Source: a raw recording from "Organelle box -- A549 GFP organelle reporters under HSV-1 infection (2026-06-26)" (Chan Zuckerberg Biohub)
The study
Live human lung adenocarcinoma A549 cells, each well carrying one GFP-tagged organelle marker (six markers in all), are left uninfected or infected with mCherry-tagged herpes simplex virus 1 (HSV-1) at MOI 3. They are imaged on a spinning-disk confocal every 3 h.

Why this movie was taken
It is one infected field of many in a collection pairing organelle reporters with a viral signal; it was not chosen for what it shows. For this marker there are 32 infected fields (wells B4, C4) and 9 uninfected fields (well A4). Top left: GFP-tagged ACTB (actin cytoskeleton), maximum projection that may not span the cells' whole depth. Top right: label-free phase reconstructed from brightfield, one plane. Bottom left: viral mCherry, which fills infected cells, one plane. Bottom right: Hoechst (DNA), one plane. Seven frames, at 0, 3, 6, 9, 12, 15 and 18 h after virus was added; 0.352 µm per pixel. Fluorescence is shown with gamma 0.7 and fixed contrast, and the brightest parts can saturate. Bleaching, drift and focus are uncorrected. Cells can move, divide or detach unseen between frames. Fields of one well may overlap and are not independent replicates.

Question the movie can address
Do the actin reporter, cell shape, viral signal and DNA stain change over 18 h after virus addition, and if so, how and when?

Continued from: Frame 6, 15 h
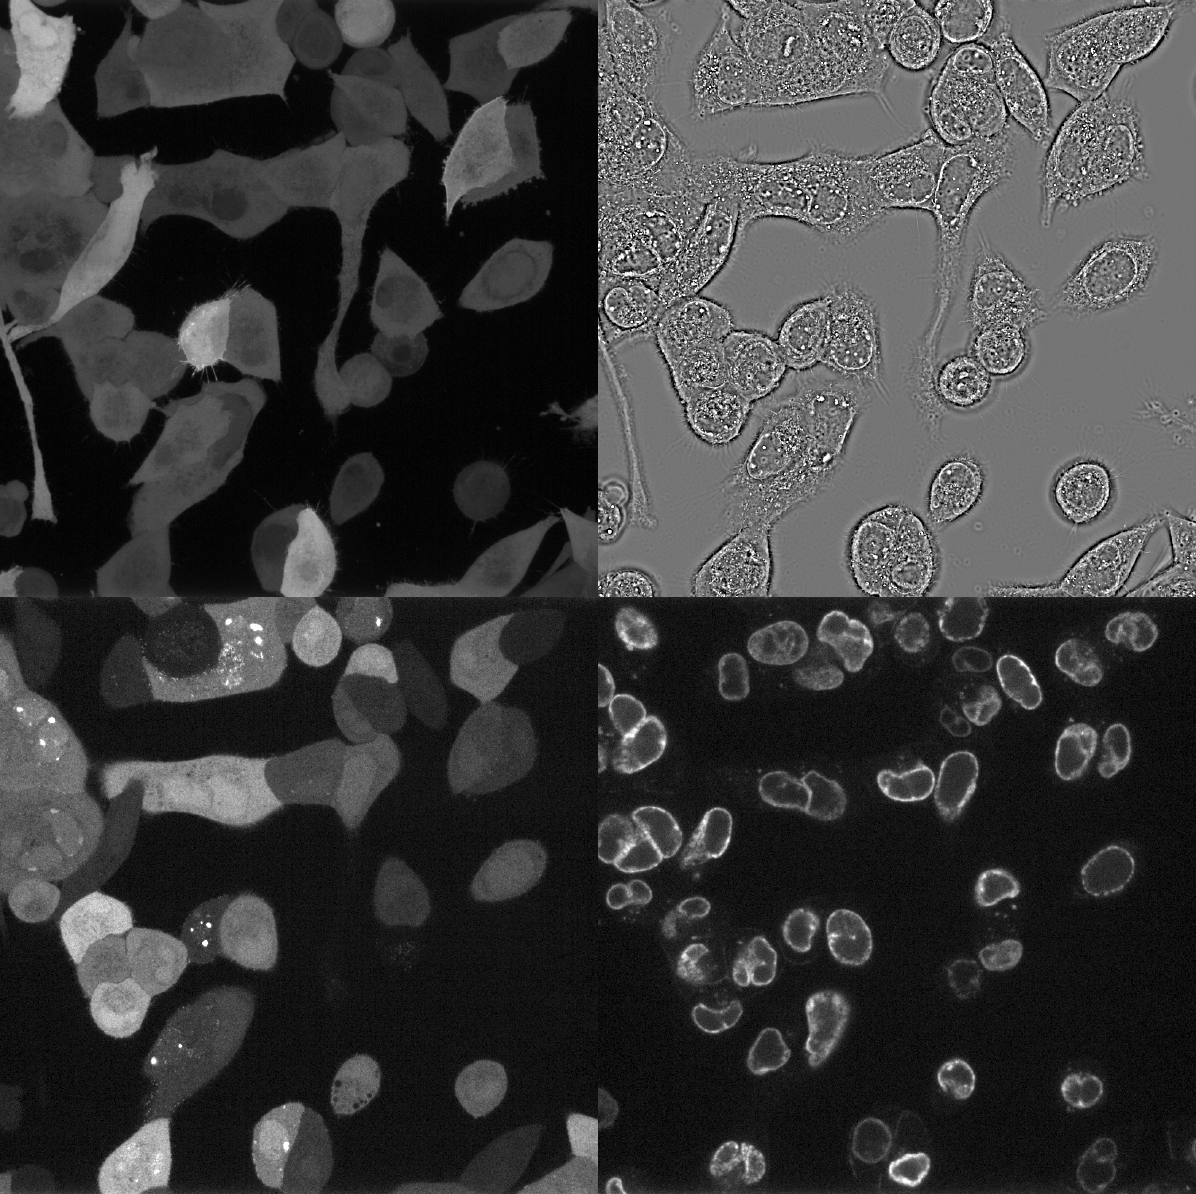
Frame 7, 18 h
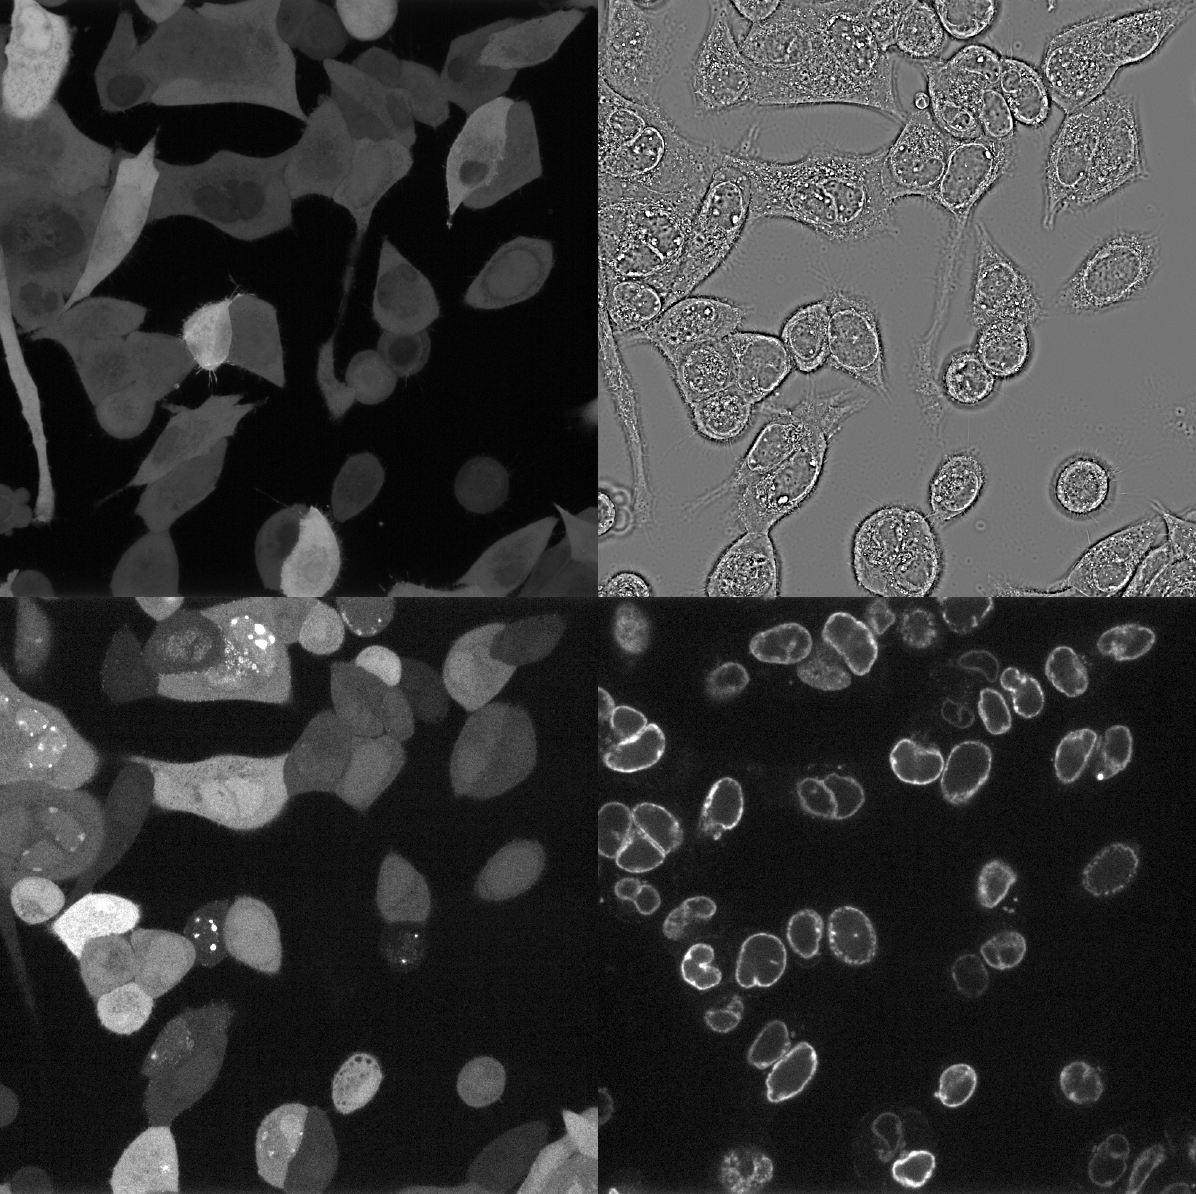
Infection is still advancing in late cells while strongly infected ones keep remodelling. The nearly mCherry-negative cell pressed into a positive neighbour now has a faint, grainy signal concentrated over its nucleus, and its Hoechst looks more rimmed. It was therefore probably at an earlier stage, either infected slowly or by that neighbour. A round cell still low in mCherry follows the same course, its fine nuclear grains joined by bright puncta as its chromatin hollows, so reporter can gather in the nucleus before it fills a cell. Hoechst rims stay beaded in several swollen nuclei, probably marginal chromatin breaking into clumps.

The brightest mCherry cell of the tight cluster flattens into a pointed polygon, whereas the strongly positive binucleate cell draws in one broad arm to a thin strand. A spread cell below the cluster also retracts, leaving spiky fibres. The vacuolated cell stays intact and brightens, arguing against lysis so far.

GFP-actin remains mainly diffuse, but its nuclear distribution differs between cells. The nuclei of the binucleate cell are clearly dark, at about 0.6 of the cytoplasm, whereas in two other spread cells the nucleus slightly outshines the cytoplasm (about 1.1). Nuclear exclusion is therefore probably lost in some infected cells and kept in others, with no nuclear filaments visible. Three uninfected fields remain flat at this time and have filled in to about 80% cover, so the retracted, patchy state goes with infection.

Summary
HSV-1 delivers its genome to the nucleus, where viral genes are expressed and DNA is replicated, while cell shape depends on the balance between adhesion and actin-driven cortical tension. At 0 h, the A549 cells formed a mostly flat sheet without visible mCherry. Many retracted by 3 h and more by 6 h, and cell cover fell from about 78% to 64% and then 44% of the field, although only one cell showed faint reporter at 3 h. About ten cells were positive at 6 h, nearly thirty at 9 h and almost all by 15–18 h. Levels rose unevenly, suggesting unsynchronised infection and perhaps some spread between neighbours.

Nuclei changed from mostly textured ovals to Hoechst rims around dark interiors, in roughly half of nuclei at 6 h and two-thirds at 9 h, as expected if replication compartments displace host chromatin. From 9 to 18 h nuclei also swelled, from a median of about 144 to 224 µm² in the plane, and some rims became beaded. From 6–9 h some rounded cells spread again, while others retracted. GFP-actin stayed largely diffuse, but its exclusion from nuclei became less evident. Many strongly positive cells remained intact at 18 h, so widespread lysis had not occurred, although cells that detached unseen would be missed.

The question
Largely answered. Cell shape changes first, beginning by 3 h, with the larger loss of cover between 3 and 6 h; later changes go both ways (6–18 h). mCherry becomes clear at 6 h, spreads through most of the field by 9 h and brightens through 18 h. Hoechst rims are already frequent at 6 h, nuclei enlarge from 12 h and beading is clear by 15 h, though the single plane and early blur limit timing. GFP-actin follows shape, without a consistent filament rearrangement. Its typical nuclear-to-cytoplasmic ratio rises from about 0.54 to 0.86 by 6 h, mostly explained by rounding, since nuclei can darken again on re-spreading; later rises in flat cells are harder to explain that way. Three uninfected fields spread from about 40% to 80% cover and show no mCherry; in the two measured further, Hoechst rims stay rare and nuclear actin exclusion persists. Two other infected fields, one from each well, repeat the retraction, rims and nuclear swelling. The changes therefore go with infection, but only one uninfected well was compared and whether it was mock-treated is not stated.

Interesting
First, cells round before detectable mCherry, and some re-spread while it rises. An early viral effect on adhesion could be followed by recovery. Uninfected cells under the same imaging do not round this way, but the inoculum could still contribute. Mock-treated and UV-inactivated virus controls, with adhesion staining, would separate these.

Second, large mCherry bodies overlap several nuclei at 12–18 h, and in late cells fine nuclear grains come first. They could be material gathered at viral assembly sites or reporter aggregates, which some fluorescent capsid-protein fusions form in nuclei (PMC3432071); the reporter's design is not given here. I am fairly sure of the overlap, but a single plane cannot prove they lie inside. Z-stacks with ICP8 and capsid staining would test this.

Third, in one flat cell nuclear swelling, a beaded Hoechst rim and a rise in nuclear GFP-actin come together between 12 and 15 h. Gaps in marginal chromatin that can hold capsids are known from other HSV-1-infected cells (PMC5378911), but whether this beading is the same, and whether the envelope leaks or actin export slows, is a guess. Single-plane GFP with lamin and capsid imaging, plus a viral polymerase inhibitor, would show whether these changes need replication and coincide with egress.

